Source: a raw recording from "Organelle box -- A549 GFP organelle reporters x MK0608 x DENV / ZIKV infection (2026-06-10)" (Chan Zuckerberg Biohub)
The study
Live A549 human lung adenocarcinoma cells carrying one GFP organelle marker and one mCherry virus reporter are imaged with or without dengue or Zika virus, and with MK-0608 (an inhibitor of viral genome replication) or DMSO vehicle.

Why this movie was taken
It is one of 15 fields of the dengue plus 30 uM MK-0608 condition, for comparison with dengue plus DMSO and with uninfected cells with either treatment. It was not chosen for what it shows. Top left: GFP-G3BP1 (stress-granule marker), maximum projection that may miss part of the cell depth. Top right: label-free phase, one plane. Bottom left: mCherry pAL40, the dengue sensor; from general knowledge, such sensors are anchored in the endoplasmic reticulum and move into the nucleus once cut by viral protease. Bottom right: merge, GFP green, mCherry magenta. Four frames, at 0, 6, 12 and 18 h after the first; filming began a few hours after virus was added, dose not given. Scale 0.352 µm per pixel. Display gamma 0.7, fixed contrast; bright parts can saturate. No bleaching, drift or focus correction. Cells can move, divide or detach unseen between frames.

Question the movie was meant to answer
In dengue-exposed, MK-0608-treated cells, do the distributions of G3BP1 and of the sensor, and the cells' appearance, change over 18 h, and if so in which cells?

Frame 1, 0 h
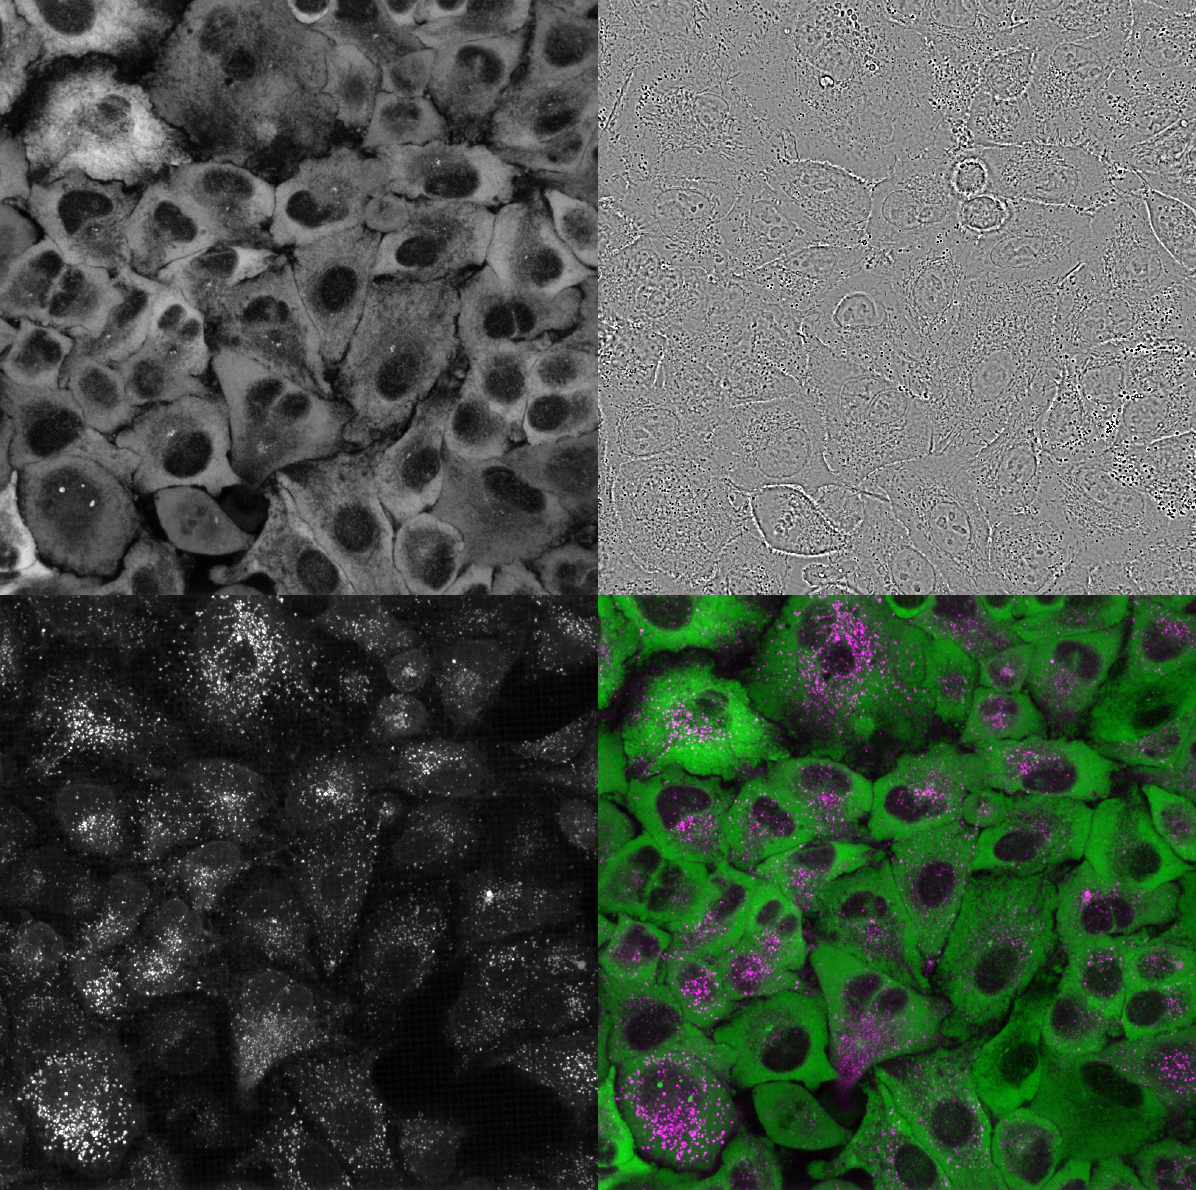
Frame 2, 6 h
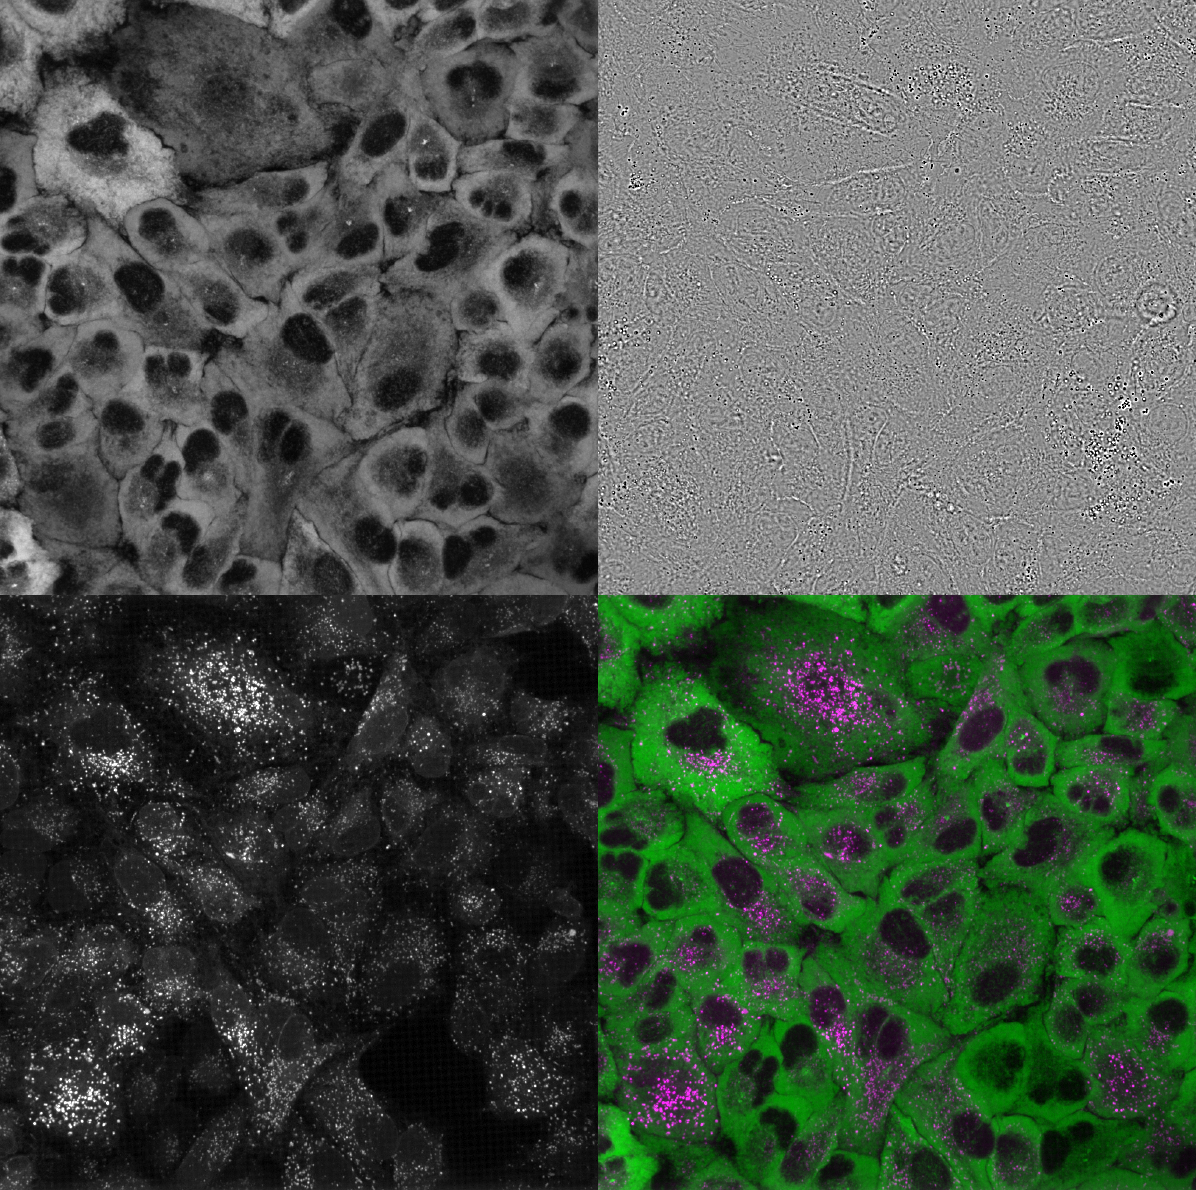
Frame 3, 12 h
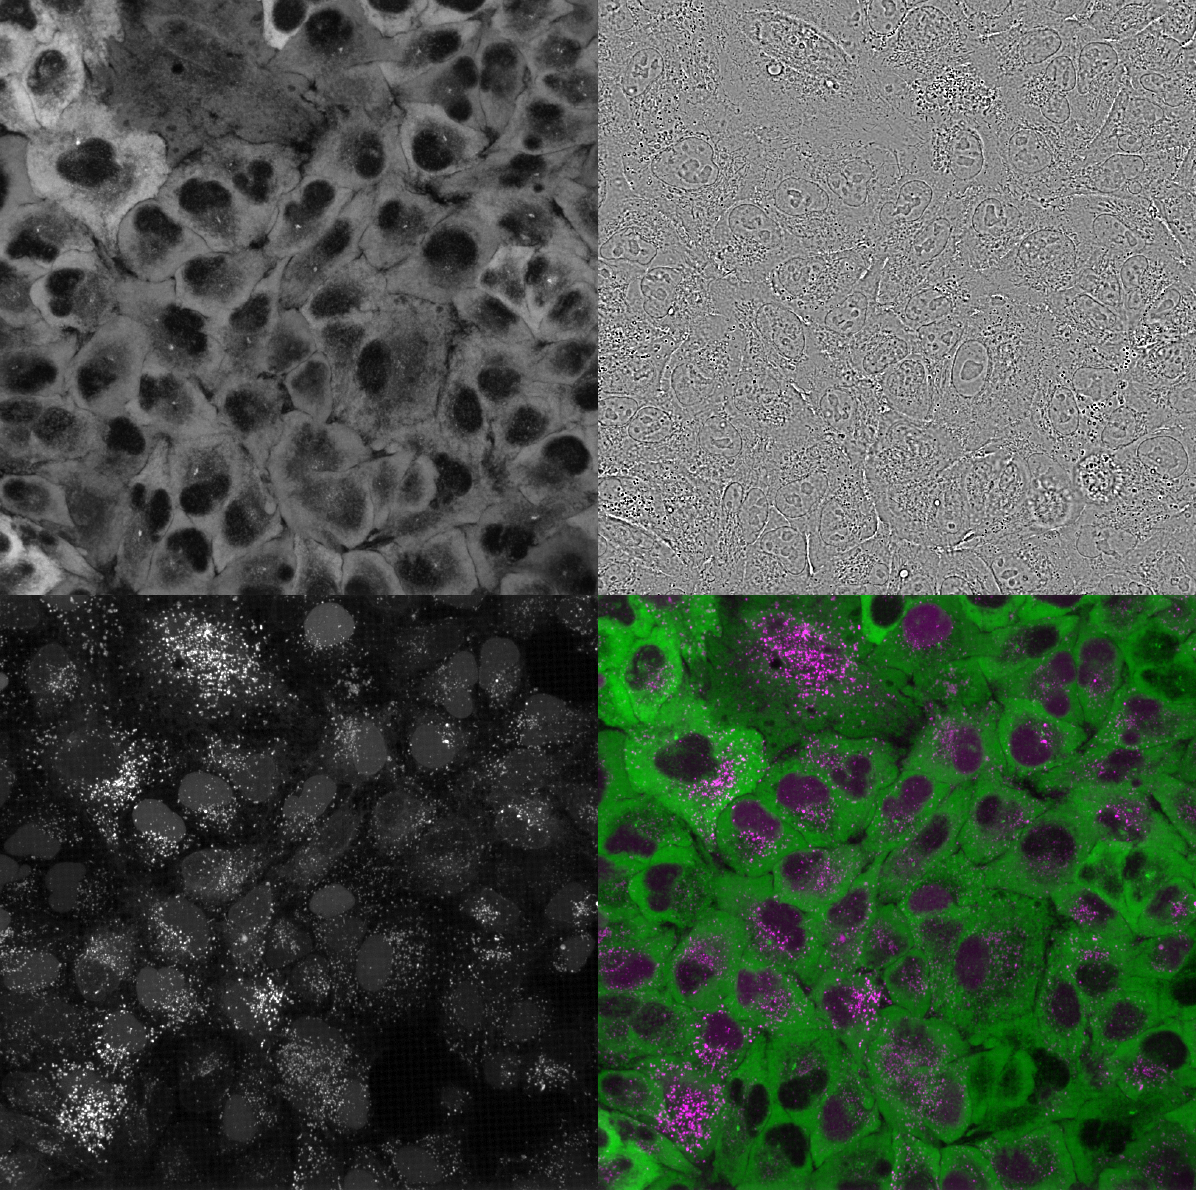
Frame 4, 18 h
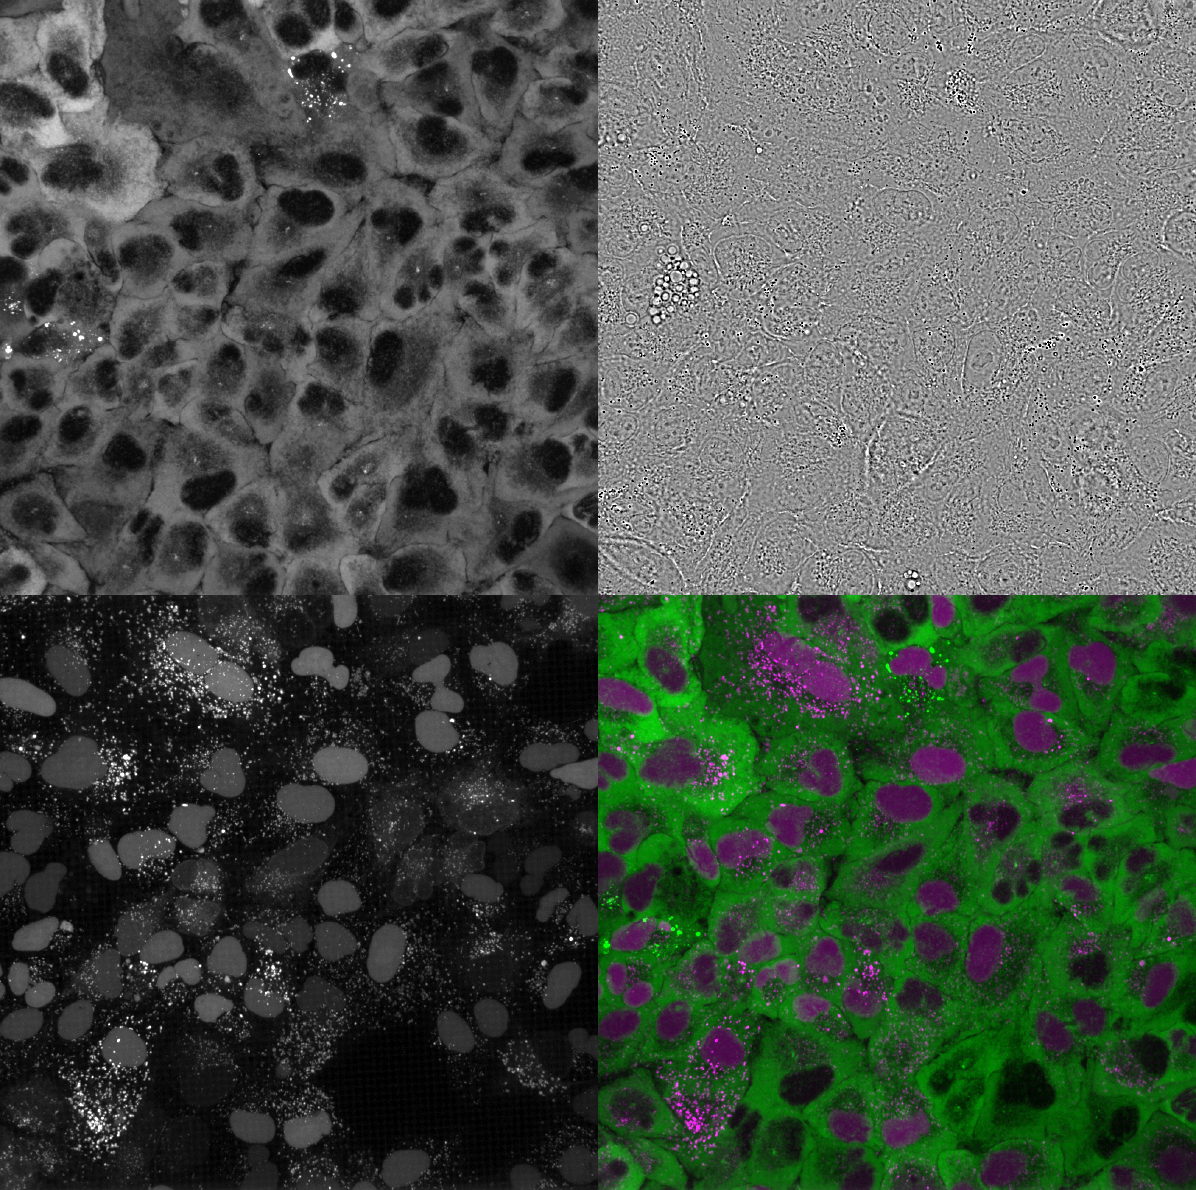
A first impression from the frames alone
Granule-like G3BP1 foci appear in only a few cells although many nuclei report protease. At 18 h bright cytoplasmic G3BP1 foci fill a few cells that sit among neighbours with dispersed G3BP1, and at least two of them have mCherry-positive nuclei. Protease activity alone therefore does not predict granules. Dengue is known to suppress granules in other work, so these cells may have been sampled in a brief granule phase, or may have reached a viral RNA load that triggers PKR before suppression takes hold. Partial replication under the drug could even favour such an imbalance, but that is a guess. Sparse, intense foci in neighbouring left-edge cells could also reflect a shared local stress.

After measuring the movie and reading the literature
Few dengue-exposed cells show stress-type granules late
Eighteen hours into filming, three cells in one of two dengue-exposed, drug-treated fields hold clusters of bright G3BP1 clumps while many neighbours with a similar infection signal do not, which resembles a known antiviral response also seen here in infected cells without the drug, although its cause in these three cells is untested.

G3BP1 marks stress granules, where stalled mRNA gathers when translation stops, and also the smaller bodies that form when RNase L is active. The first reader saw such foci in a few drug-treated cells at 18 h, although many nuclei carried the cleaved dengue reporter.

What could not be tested comes first: there is no second granule marker, no dsRNA or p-eIF2alpha stain, no replicate well and no minutes-scale timing. The second drug field did not repeat the finding (0 strict clusters).

The observation itself holds. At 18 h, 3 clusters of 28, 10 and 7 round foci appear; earlier frames have none above 3. Two of the 3 cells have clearly positive nuclei (92nd and 79th percentile of 53 regions); the third reads at the uninfected level and is cut by the edge. Red bleed-through is unlikely in the two main cells but not excluded in the third. Maximum projection could misassign foci between overlapping cells.

Controls link such foci to infection, mainly through the DMSO arm: strict clusters at 18 h number 12 and 3 in dengue plus DMSO, 3 and 0 in dengue plus drug, and 0 in all 8 uninfected frames. By the lenient cut, the drug arm (3 of 107) is not separable from uninfected (1 of 85) by count. A drug reduction is suggested but rests largely on one DMSO field, since one drug and one DMSO field are equal. The guess that partial replication favours granules gains no support.

Reporter level did not separate granule cells in C3_11 (21 against 32, p=0.91), C3_2 (p=0.24) or here (p=0.43, n=3), although the same measure distinguishes infected from uninfected medians. This supports the narrow claim that cumulative reporter does not predict granules at this snapshot; it does not prove independence.

The best explanation, about 70% for these three cells, is a late antiviral granule response. The cause is untested. Known work fits: PKR-dependent eIF2alpha phosphorylation after 12 h in dengue-infected A549 cells, frequent RNase L activation, and virus-induced granules that are rare per snapshot but transient in more cells. Small round foci without loss of diffuse G3BP1 keep RNase L-dependent bodies about as likely as stress granules. Adjoining vacuolated or textured bodies keep a local stress at about 20%. Suppression of granules by dengue is disputed: a review says flaviviruses do not inhibit G3BP1, while Huh7 work detected no granules.

The record reports no result. The nearest opened work, PMC11234502, already describes the minority pattern; only the same-cell pairing with a protease reporter and MK-0608 is left as new.

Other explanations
(1) RNase L-dependent bodies rather than stress granules, about even within the best explanation: for - small, round, no consistent fall of diffuse G3BP1; dengue-infected A549 cells frequently activate RNase L; poly(I:C)-treated wild-type A549 formed only these bodies. Against - size in resized frames is not decisive; no RNA or PABP marker. (2) Local stress or dying neighbours, about 20%: for - vacuolated or textured phase bodies adjoin the granule cells, the other drug field was negative, and its small cluster at x377 y170 lies in disrupted-looking debris. Against - DMSO granule cells look intact with no obvious such body beside them (by eye, one phase plane). (3) Background foci, about 7%: lenient-cut clusters do occur in uninfected fields, 6-7 foci with peaks 64-69, as texture in bright cells or a small fragment; none survive cut 80. (4) Partial replication under drug favours granules, about 3%: not supported, since neither drug field exceeds either DMSO field by the strict cut (3, 0 vs 12, 3). (5) Bleed-through: low for the two main cells, not excluded for the edge cell; C3_11 cells gave 4.4 vs 4.2 and 3.6 vs 2.5.

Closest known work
Nearest: PMC11234502 (opened, passages), review: virus-induced stress granules seen in a small percentage of fixed infected cells but transient in more cells live; flaviviruses do not inhibit G3BP1, and PKR activation gives granules; RNase L-dependent bodies hold sfRNA in dengue infection. Same: minority of cells at a snapshot. Differs: no protease reporter or MK-0608 in the passages read. Left as new: only the pairing of GFP-G3BP1 with a protease reporter in the same live cells, with and without MK-0608, and the lack of separation by reporter level.
PMC10653888 (opened, passages): dengue-4/Zika, A549, PKR-dependent p-eIF2alpha after 12 h. Differs: blot and flow cytometry.
PMC8177694 (opened, passages): dengue-2, A549, RNase L active in most, not all, infected cells. Differs: smFISH, fixed.
PMC7008361 (opened, passages): small G3BP1 bodies by poly(I:C), no dengue in passages read.
PMC5225315 (opened, passages): Huh7; no stress granules detected in dengue, cites earlier few sporadically oscillating ones.
PMC8857493 (opened, passages): granules in DENV-infected cells when VCP-NPL4 is blocked.
PMC3873964 and PMC8942376 (granule oscillation, stochastic switch): attempted, not open. PMC9640912: dengue protease-cleavage live reporter, abstract only.

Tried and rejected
Lenient focus cut (40): clusters in every condition, dropped as non-specific. Diffuse-pool depletion in granule cells: not found (0.222 vs 0.226; 0.255 vs 0.205; 0.187 vs 0.161 outside), which does not favour large stress granules but is confounded by expression. Focus or exposure change: GFP median 80 to 76 and sharpness 20.0 to 18.4, not a cause of three local clusters.
Projection and display: GFP is a maximum projection, so foci from overlapping cells or debris above can be drawn into one cell and foci at other depths missed; this could misassign the foci, but the same projection gives no strict cluster in 8 uninfected frames. Fixed-cut detection is less sensitive in dimmer fields: the uninfected drug field has GFP median 59-63 against 76 in main frame 4; the uninfected DMSO field (75-84) is comparable. Gamma and saturation prevent intensity comparison of the brightest foci. Only 2 of 15 drug fields were examined. Four further movies decoded on disk were not read, to keep to the five-movie limit. Persistence or oscillation is not testable at 6 h spacing.

